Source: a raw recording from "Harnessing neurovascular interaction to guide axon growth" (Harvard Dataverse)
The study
The authors grow microvessels from human brain endothelial cells (hCMEC/D3, unlabelled) and GFP-labelled human brain vascular pericytes in a collagen/hyaluronan hydrogel inside a microfluidic device, and study vessel alignment, barrier function and the relation between vessels and axons. No neurons or axons are described in this assay.

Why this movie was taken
It is one of many stage positions recorded in a barrier assay, in which 4-kDa FITC-dextran is perfused through the gel, outside the vessels, with or without thrombin. This file is static culture (read as grown without flow), no thrombin named, day 5 according to the paper. It is a single confocal plane in one 488 nm channel: grey shows both GFP (bright cells) and dextran (diffuse); cells or lumens that exclude dye look dark. The field was not chosen for its content and need not contain a lumen. 72 frames, 60 s apart: frames 1-60 are 0-59.0 min, frames 61-72 are 65.4-76.4 min, joined across a pause. Perfusion onset and pump rate are unrecorded. 0.82 µm/pixel, field about 630 µm wide; smoothed, fixed contrast, gamma 0.7. Not registered, so gel or focus drift can move cells or take them out of the plane; abrupt view changes and horizontal seams are imaging artefacts.

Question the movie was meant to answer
How does dextran fluorescence change over time in the gel and in any vessel lumens, and does dye enter them?

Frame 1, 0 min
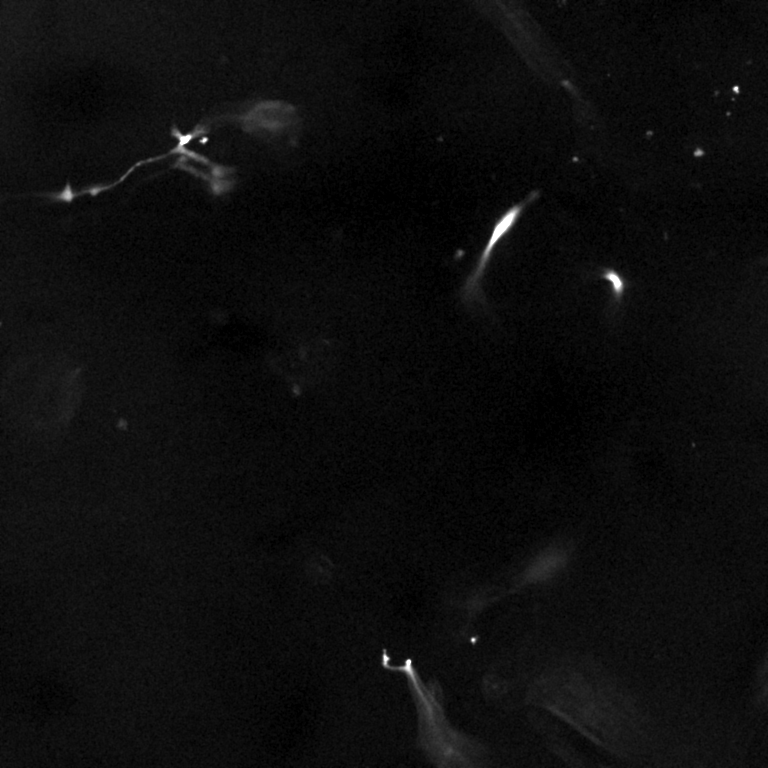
This gel is a small model of brain microvasculature: unlabelled hCMEC/D3 endothelial cells assemble into tubes within collagen/hyaluronan, and GFP-expressing pericytes spread through the matrix and can settle against them. In the brain, endothelial tight junctions and low vesicular transport keep even small solutes from crossing freely, and pericytes help maintain that barrier. Here the test runs from outside in: 4-kDa dextran, small enough to move readily through a hydrated gel, is supplied around the vessels. A sealed lumen should stay dark as the gel brightens, whereas leaky junctions or an open end would let it fill.

At this moment the gel holds little detectable dextran, so nearly all the signal is pericyte GFP. The pericytes are elongated and sparse: one is a tapered spindle, another extends a long, thin, beaded process from a branching node, and a third fans out from a narrow tip, shapes typical of cells gripping a fibrous matrix. Fainter, broader bodies are probably pericytes partly outside the confocal plane, and the small bright specks may be cell fragments or cut processes. No vessel can be identified yet, since without surrounding dye an unlabelled endothelial tube and its lumen are as dark as empty gel.

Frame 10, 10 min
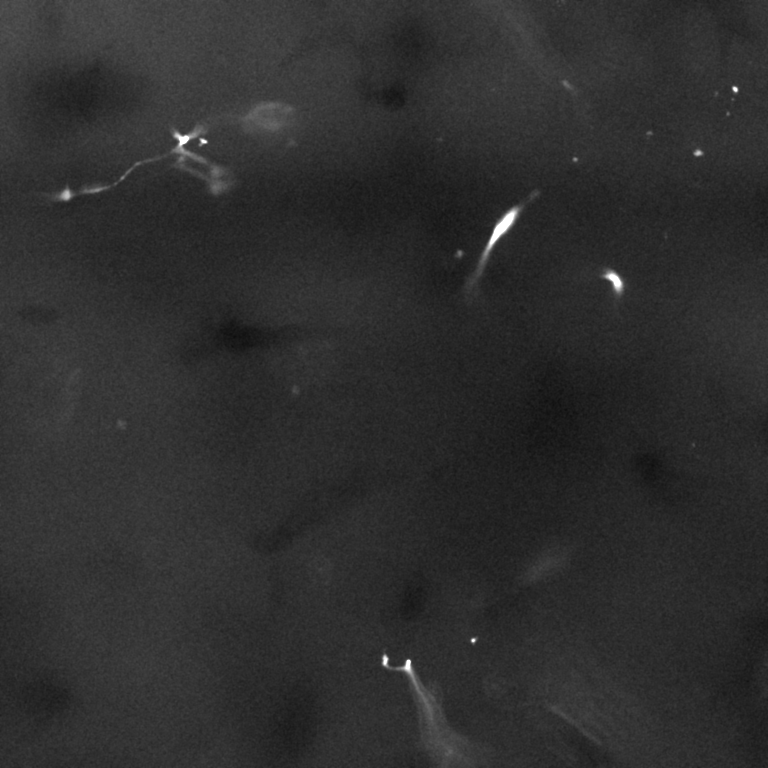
4-kDa dextran is spreading into the gel and revealing what was invisible before. The matrix brightens steadily throughout, so supply is still outpacing equilibration, and it remains uneven, stronger toward the upper and left parts of the field. A molecule this small can diffuse a few hundred micrometres through a hydrated gel in ten minutes (about 150 µm²/s in water, PMC3821608), so diffusion alone could account for this, though flow through the matrix may contribute.

As dye surrounds them, unlabelled structures emerge by exclusion: a compact body with a long tapering extension left of centre, an oblique streak over 100 µm long below it, and several rounder bodies. They are probably endothelial cells or cords, though GFP-negative pericytes could look similar. None shows a wall enclosing a separate lumen, so darkness here could simply mean intact cell membranes rather than a working junctional barrier. Two were already faintly dark at 0 min, suggesting some dye was present then.

The GFP pericyte bodies hold their position, but not every tip is still: the upright spike on the fan-shaped pericyte's forked end drops by about 3 µm, and a small separate GFP piece beside the branched node changes outline and orientation from minute to minute. The fainter pericytes lose contrast mainly because the surrounding gel brightens.

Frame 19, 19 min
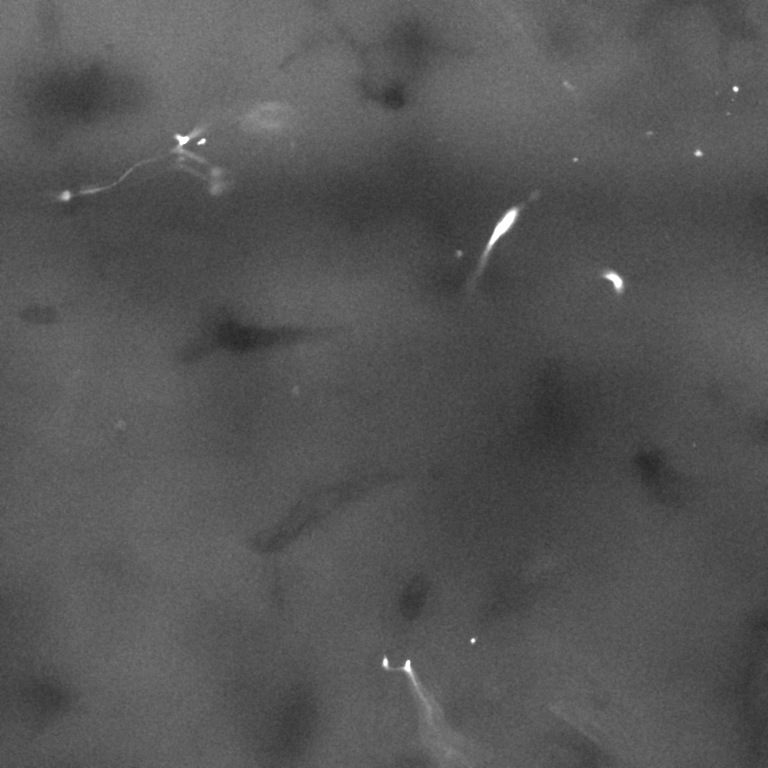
Dextran keeps accumulating in the gel at its fastest rate so far, without a plateau, so the matrix has not equilibrated with its supply. Brightening is gradual across the whole field, with no front and no sudden entry into any structure. The side nearest the branched pericyte's long process was ahead at 10 min, by about 30% over the opposite side, and that lead has shrunk to little over 10%, as expected if dye reached that side slightly earlier. The darker horizontal band keeps its relative darkness and is more likely optical.

The stronger contrast resolves more dye-excluding cell shapes. The compact body left of centre now has a short second process opposite its long one, more like a single spread cell than a vessel, and fine branches emerge near the top. The long oblique structure has darker margins around a slightly paler interior. That could be a narrow tube with some dye inside, but also a flattened cell only partly in the plane; since the interior does not brighten separately from the gel, it does not demonstrate leakage.

The faint pericyte at lower right fades into the background, as expected if its GFP volume excludes dextran while the surrounding gel brightens. The bright pericyte bodies stay put, while the fan-shaped pericyte's spike shortens further and the faint flared foot of the spindle disappears into the gel signal.

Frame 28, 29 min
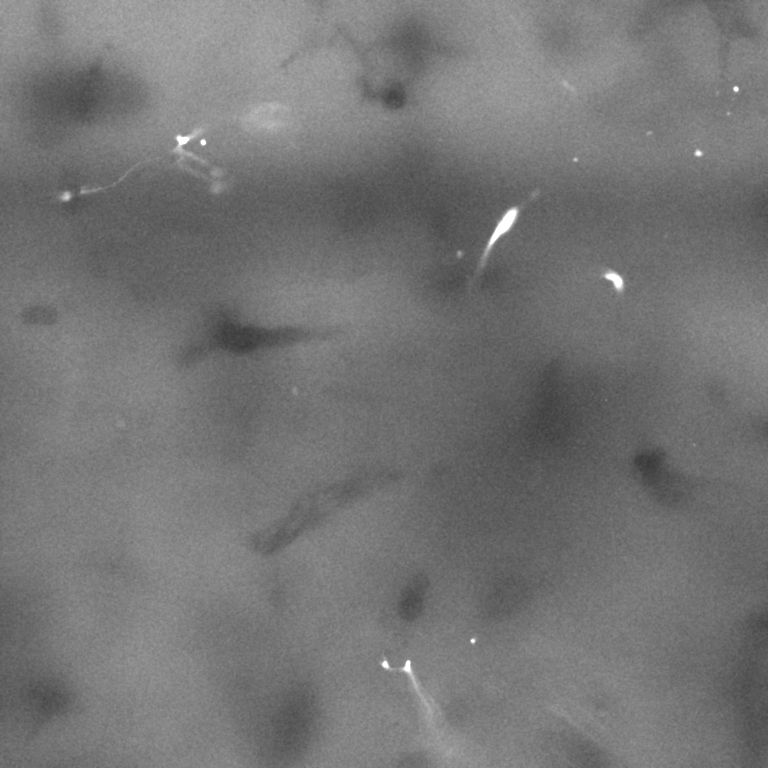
Dextran is still loading the gel at nearly its peak rate, with the matrix over half as bright again as at 19 min and no plateau, so supply and matrix remain out of equilibrium. The compact unlabelled cell left of centre keeps its contrast and both processes, consistent with intact membranes excluding dye; the slight rise in grey over it is probably out-of-focus dextran light rather than uptake.

The faint GFP pericyte at lower right has now turned darker than the gel in the same place. A constant GFP signal in a cell that keeps dye out would invert this way, so pericytes too can appear as dark, dye-excluding shapes. The long oblique structure shows a mottled interior, but its contrast with the gel is unchanged; that fits a thin, spread cell or cord at least as well as a dye-filled tube, so there is still no lumen here to test.

Dye-excluding patches now flank the lower tail of the spindle-shaped pericyte. They may be an unlabelled cell beside it, possibly endothelial, or partly the pericyte's own flared foot, which carried faint GFP there at 0 min. The separate GFP piece beside the branched node stops turning early in this interval and settles into a compact shape, perhaps a cell fragment. The fan-shaped pericyte's spike has sunk into a rounded, tilted tip, while the main pericyte bodies stay anchored.

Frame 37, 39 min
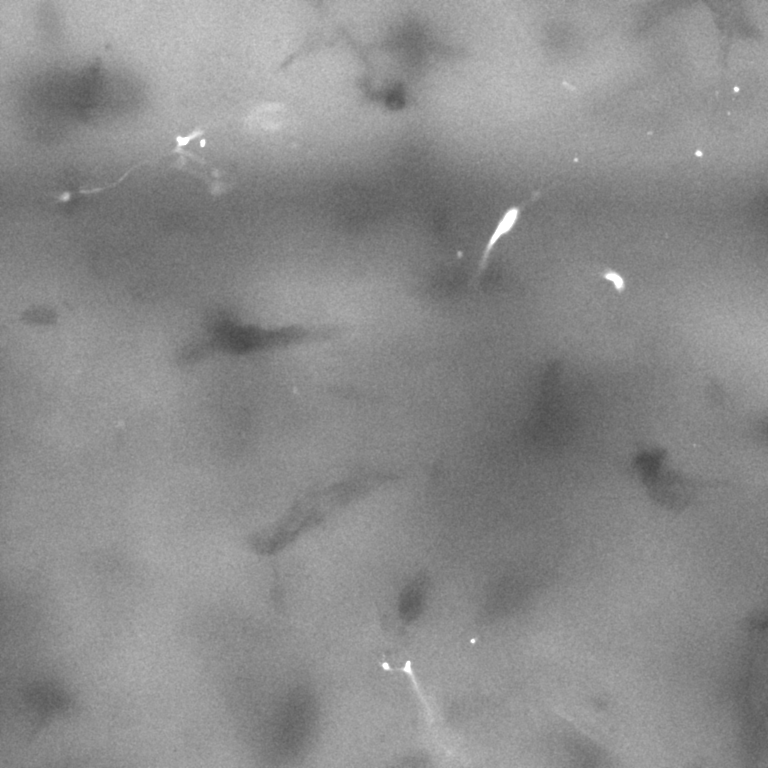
Dextran is still accumulating across the gel, by a little over a quarter in these nine minutes though more slowly than before, so the matrix remains short of equilibrium with its supply. The compact unlabelled cell left of centre still excludes dye and keeps both processes, so its membrane appears intact even after prolonged exposure.

The long oblique structure brightens only in step with the gel: its interior holds at about 84% of the gel beside it, along both its lower and upper parts. A closed tube slowly taking up dye should gain on its surroundings, and this does not, so there is no sign of progressive leakage; constant overlap with out-of-focus dextran light, or a space that equilibrated early, would both look like this. No separate wall and lumen can be followed. The thin extension of the cell at right has become clearer as dye outlines it.

A dye-excluding patch has become distinct around the bead at the far end of the branched pericyte's long process, so a cell body lies there, either the pericyte's own or a neighbour it reaches. The GFP pericyte bodies stay anchored. The small piece beside the branched node remains separate and slightly elongated, and the finest processes fade against the brighter gel.

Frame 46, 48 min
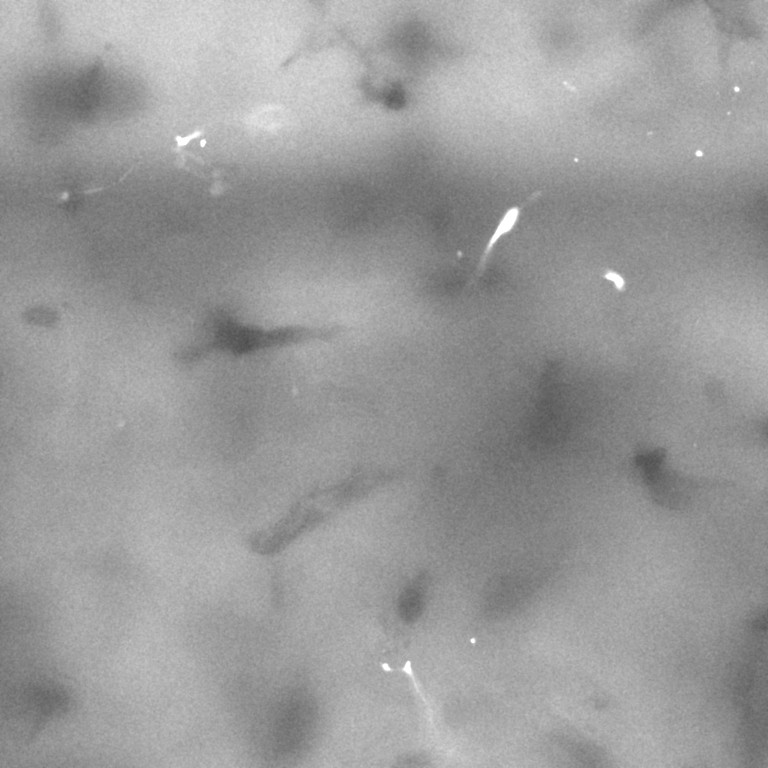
4-kDa dextran is still entering the gel: the matrix gains about 16% over these nine minutes, at roughly half its peak rate. A shrinking concentration difference between supply and gel would slow loading this way, though no plateau is established.

The compact unlabelled cell left of centre and the cell at right still exclude dye, with their processes in place, so their membranes continue to hold. The long oblique structure keeps its length, position and contrast, its interior still about 84% as bright as the gel beside it and bounded in places by thin darker margins. It neither gains on the gel nor falls behind, so no filling is seen; an early-equilibrated narrow tube and a thin, flattened cell overlaid by out-of-focus dextran light remain possible.

The GFP pericyte bodies remain anchored. The bead at the far end of the branched pericyte's long process loses about half its excess over the gel, more than the brighter background should cause, so GFP there has probably left the plane or the tip has drawn back. The arm on the other side of the same node stays bright, which argues against a general loss of GFP.

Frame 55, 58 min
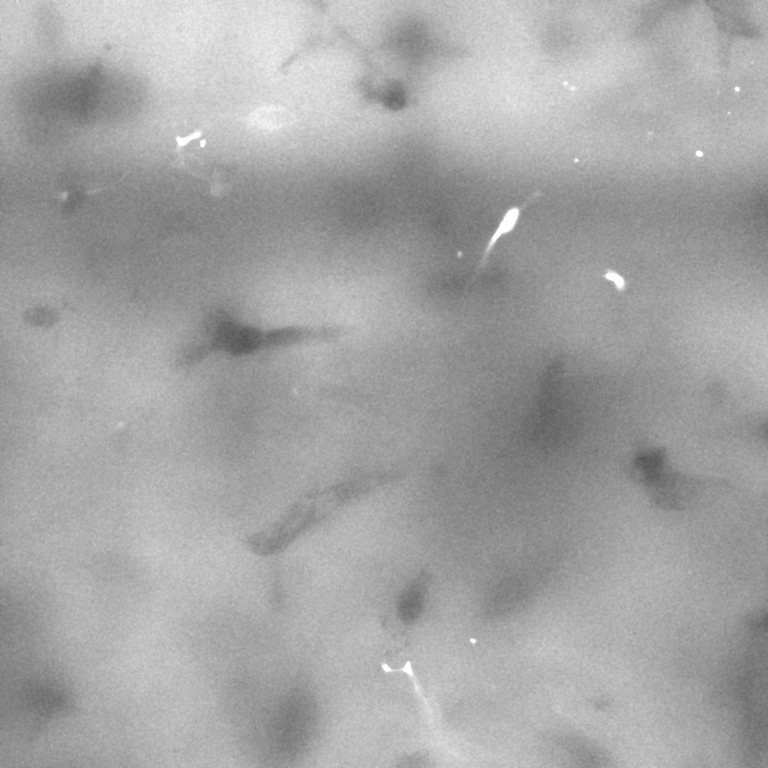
The gel is still loading, but more slowly: the matrix gains about 9% over these nine minutes, at a little over a third of its peak rate, so supply and gel are approaching balance without having reached it. The bright and dim regions now persist rather than evening out. As 4-kDa dextran should smooth such differences over this time, they more likely reflect optics or out-of-focus cells than real concentration gradients.

The compact unlabelled cell left of centre and the cell at right still exclude dye, so their membranes hold. The long oblique structure keeps its pale, mottled interior, thin margins and constant contrast with the gel, leaving both a dye-equilibrated tube and a thin cell possible.

The GFP pericyte bodies remain anchored. The small piece beside the branched node stays separate from it, with near-gel signal between them, so it is more likely a detached fragment than a process tip. The fan-shaped pericyte's two tips are joined by a thin GFP bar, so both belong to one forked end. The bead on the branched pericyte's long process fades further. A small GFP streak near the top now reads as two clearer spots, perhaps debris breaking up or turning, or a slight focus shift.

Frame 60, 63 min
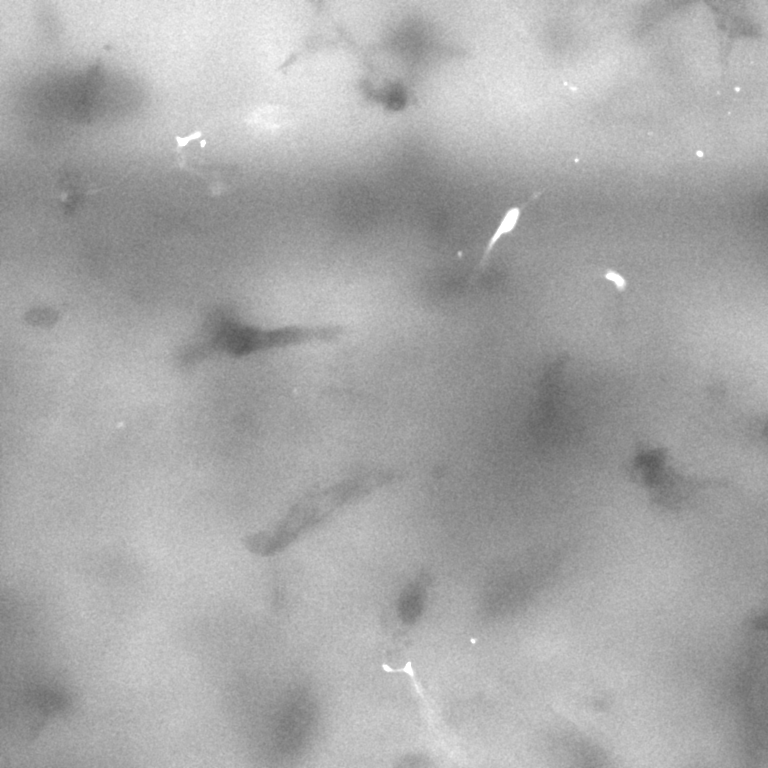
Dextran is still creeping up in the gel: the matrix gains about 3% over these five minutes, at roughly a quarter of its peak rate. Supply and gel are therefore nearing balance but have not reached it, and there is no sign of washout.

The compact unlabelled cell left of centre and the cell at right still exclude dye and keep their processes, so their membranes still hold after about an hour. The long oblique structure is unchanged in length, position and contrast, with no filling relative to the gel. No lumen has appeared in which to test the barrier.

The GFP pericyte bodies remain anchored. The spindle's body is blunt and its visible lower tail is shorter than it was earlier, while its upper tip keeps its place; slow withdrawal or a tail tilting out of the plane could do this. The bead at the far end of the branched pericyte's long process has almost vanished against the dye-excluding patch around it. The fragment beside the branched node stays separate, and the two GFP spots near the top remain distinct.

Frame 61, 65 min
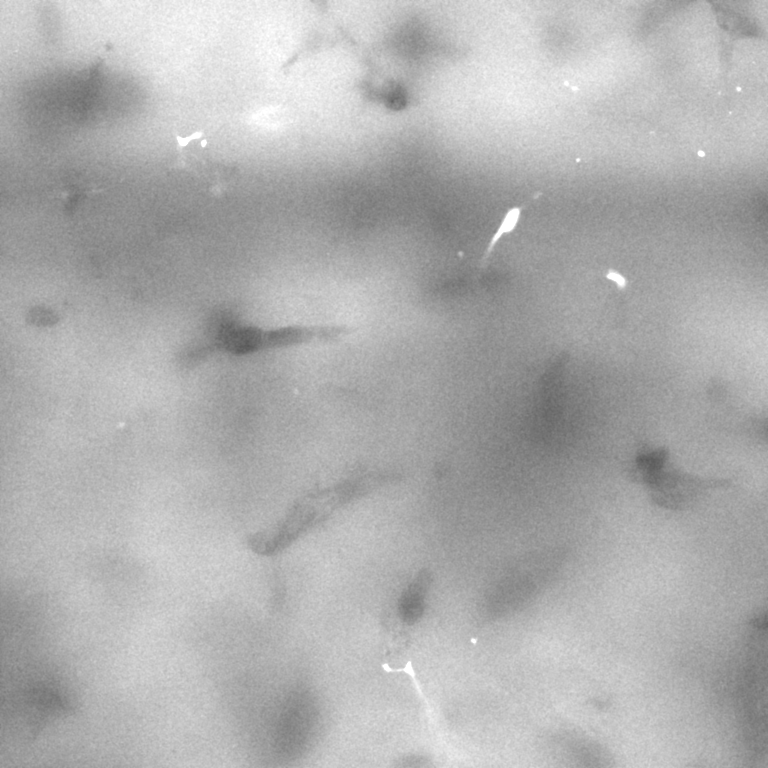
The gel gains about 6% more dextran signal across the recording pause, which separates these two frames, so a little over six minutes have really passed. Loading therefore went on while imaging stopped, at least as fast as just before; recovery from any bleaching caused by imaging could add a little. No front or washout accompanies the rise.

The dye-excluding cells come through the pause unchanged. The compact cell left of centre and the cell at right, including its thin extension, keep the same contrast as before it, and the whole scene is displaced by only about 1 µm. Their membranes therefore still keep dextran out, and their processes have neither grown nor withdrawn detectably.

The oblique structure brightens in step with the gel, staying at about 84% of its level, with the fine process below its lower end still visible. That process leans toward a spread cell, but a single plane cannot exclude a dye-equilibrated tube. The GFP pericyte bodies remain anchored.

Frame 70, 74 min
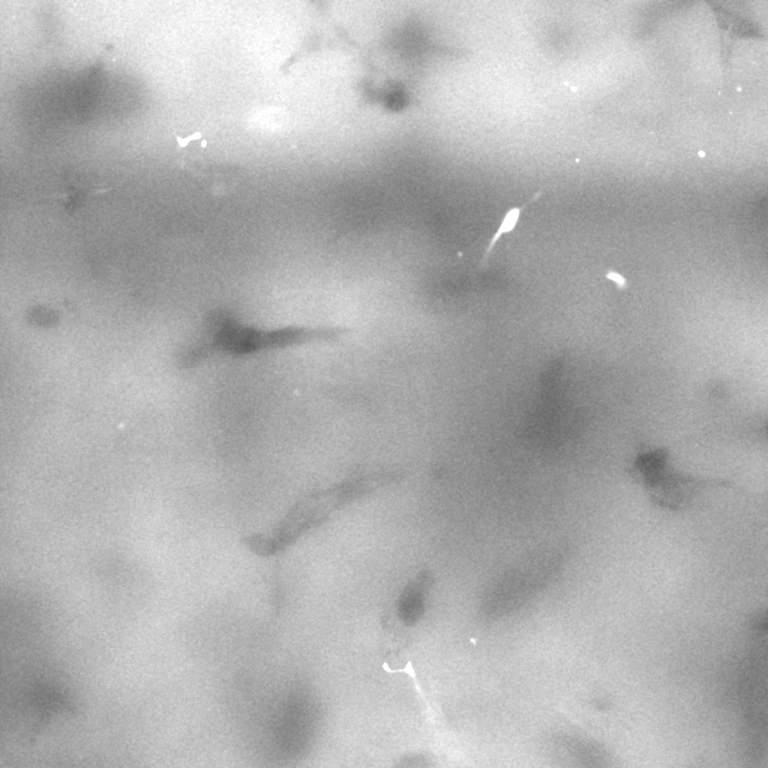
The gel has reached a dextran plateau: the matrix rises by only about 1% over these nine minutes, with no front or washout, so supply and matrix are now near balance. The compact unlabelled cell left of centre and the cell at right still stand out dark, consistent with intact membranes excluding 4-kDa dye after more than an hour.

The long oblique structure keeps its contrast, its interior still at about 84% of the gel beside it. The cell at right keeps its thin extension. With the dye level now flat, these steady ratios give no hint of slow entry into either.

The GFP pericyte bodies stay anchored. The spindle's upper tip keeps its place, but its lower tail looks shorter and fainter although the gel is no longer brightening, so rising background alone does not explain the loss; slow withdrawal and a tilt out of the plane both could. This position therefore reports dye loading of the gel and exclusion by cells; without an identifiable lumen, it cannot say whether the endothelial barrier is tight or leaky.

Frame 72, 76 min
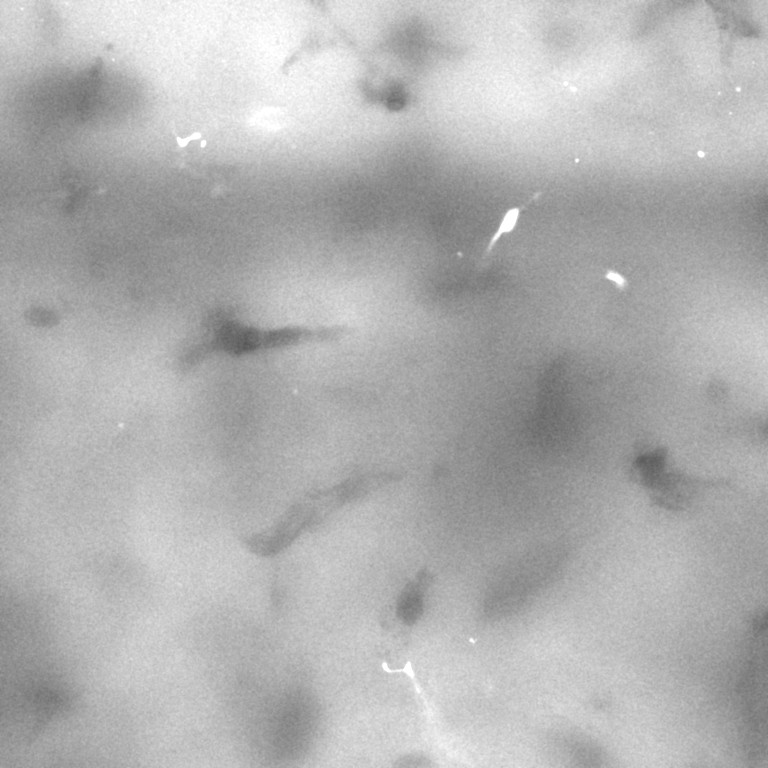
The gel stays at its dextran plateau over these last two minutes, with no front, washout or sudden filling of any structure. The compact unlabelled cell left of centre and the cell at right remain dark, so neither has become grossly permeable to 4-kDa dextran.

The long oblique structure keeps its length, course and contrast with the gel. A closed tube filling with dye should brighten inside relative to its surroundings, which this does not. The spindle pericyte's upper process remains a faint, broken line while its body stays put, with no remodelling evident in so short a time.

Just above the forked tip of the fan-shaped pericyte, a dye-excluding body has a faint, speckled extension toward the fork, probably a thin part of the same cell, though one plane cannot establish contact. The recording ends with a dye-loaded gel and excluding cells, but no identifiable lumen, so endothelial barrier function here remains untested.

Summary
Human brain endothelial cells and GFP pericytes share a collagen/hyaluronan gel, and 4-kDa dextran supplied outside any vessels tests whether the endothelium keeps solute out. At 0 min the gel held little dextran and elongated GFP pericytes dominated. Dextran then loaded the matrix without a visible front, fastest from 10 to 29 min and progressively slower to 63 min, when it was still rising at about a quarter of its peak rate. It rose about 6% more across the recording pause, between the frames labelled 63 and 65 min, and only then levelled off (about 1-2% from 65 to 76 min). The side nearest the branched pericyte's long process led by a few minutes. Diffusion could explain this, though flow through the gel may have helped.

As dye surrounded them, unlabelled cells appeared by exclusion. The compact cell left of centre and the cell at right stayed dark to the end, consistent with intact membranes. A long oblique structure had a pale, mottled interior, fitting either a thin spread cell or a narrow tube. The pericyte bodies stayed anchored while several of their tips shortened or faded.

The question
The movie answers this partly. Dextran clearly rises in the gel: compare 0, 29 and 48 min for loading, and 65 and 76 min for the plateau. Display brightness is not concentration, so the curve is relative, but almost none of the gel reaches saturation.

It does not answer whether dye enters lumens, because none can be identified. Persistent darkness in the two clearest cells (29–76 min) shows cellular exclusion, not junctional tightness. The oblique structure brightened strictly in step with the gel, at about 83–85% of its level from 19 to 76 min, so it shows no progressive filling. A space that equilibrated early would look the same, so this proves neither a barrier nor a leak.

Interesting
1. GFP cells contrast differently with dextran. The faint pericyte at lower right is brighter than the gel until about 19 min and darker from 29 min, and its difference from the gel falls in direct proportion to the dextran signal. That is what constant GFP in a dye-excluding cell predicts, and I am fairly sure of it. The oval body beside the branched node stays brighter than the gel; it may have more GFP, lie out of plane or be permeable. So a dark shape need not be endothelial. Red dextran, z-stacks and a viability dye would test this.

2. Pericyte tips may remodel while bodies stay anchored. The fan-shaped pericyte's upright spike drops by about 7 µm by 29 min, the spindle's body becomes blunter and its lower tail shortens, and the far bead of the branched pericyte's process fades. The spindle's tail still shortens after the gel stops brightening, so background is not the whole cause, but some small specks change in sharpness, so slow focus drift may contribute. Confidence is moderate for the change, low for its cause. Registered z-stacks with a membrane label, with and without actomyosin inhibition, would test this.

3. The oblique structure could be an immature endothelial cord or narrow tube. Confidence is low. CD31 and ZO-1 staining with z-stacks would show its identity and any lumen.

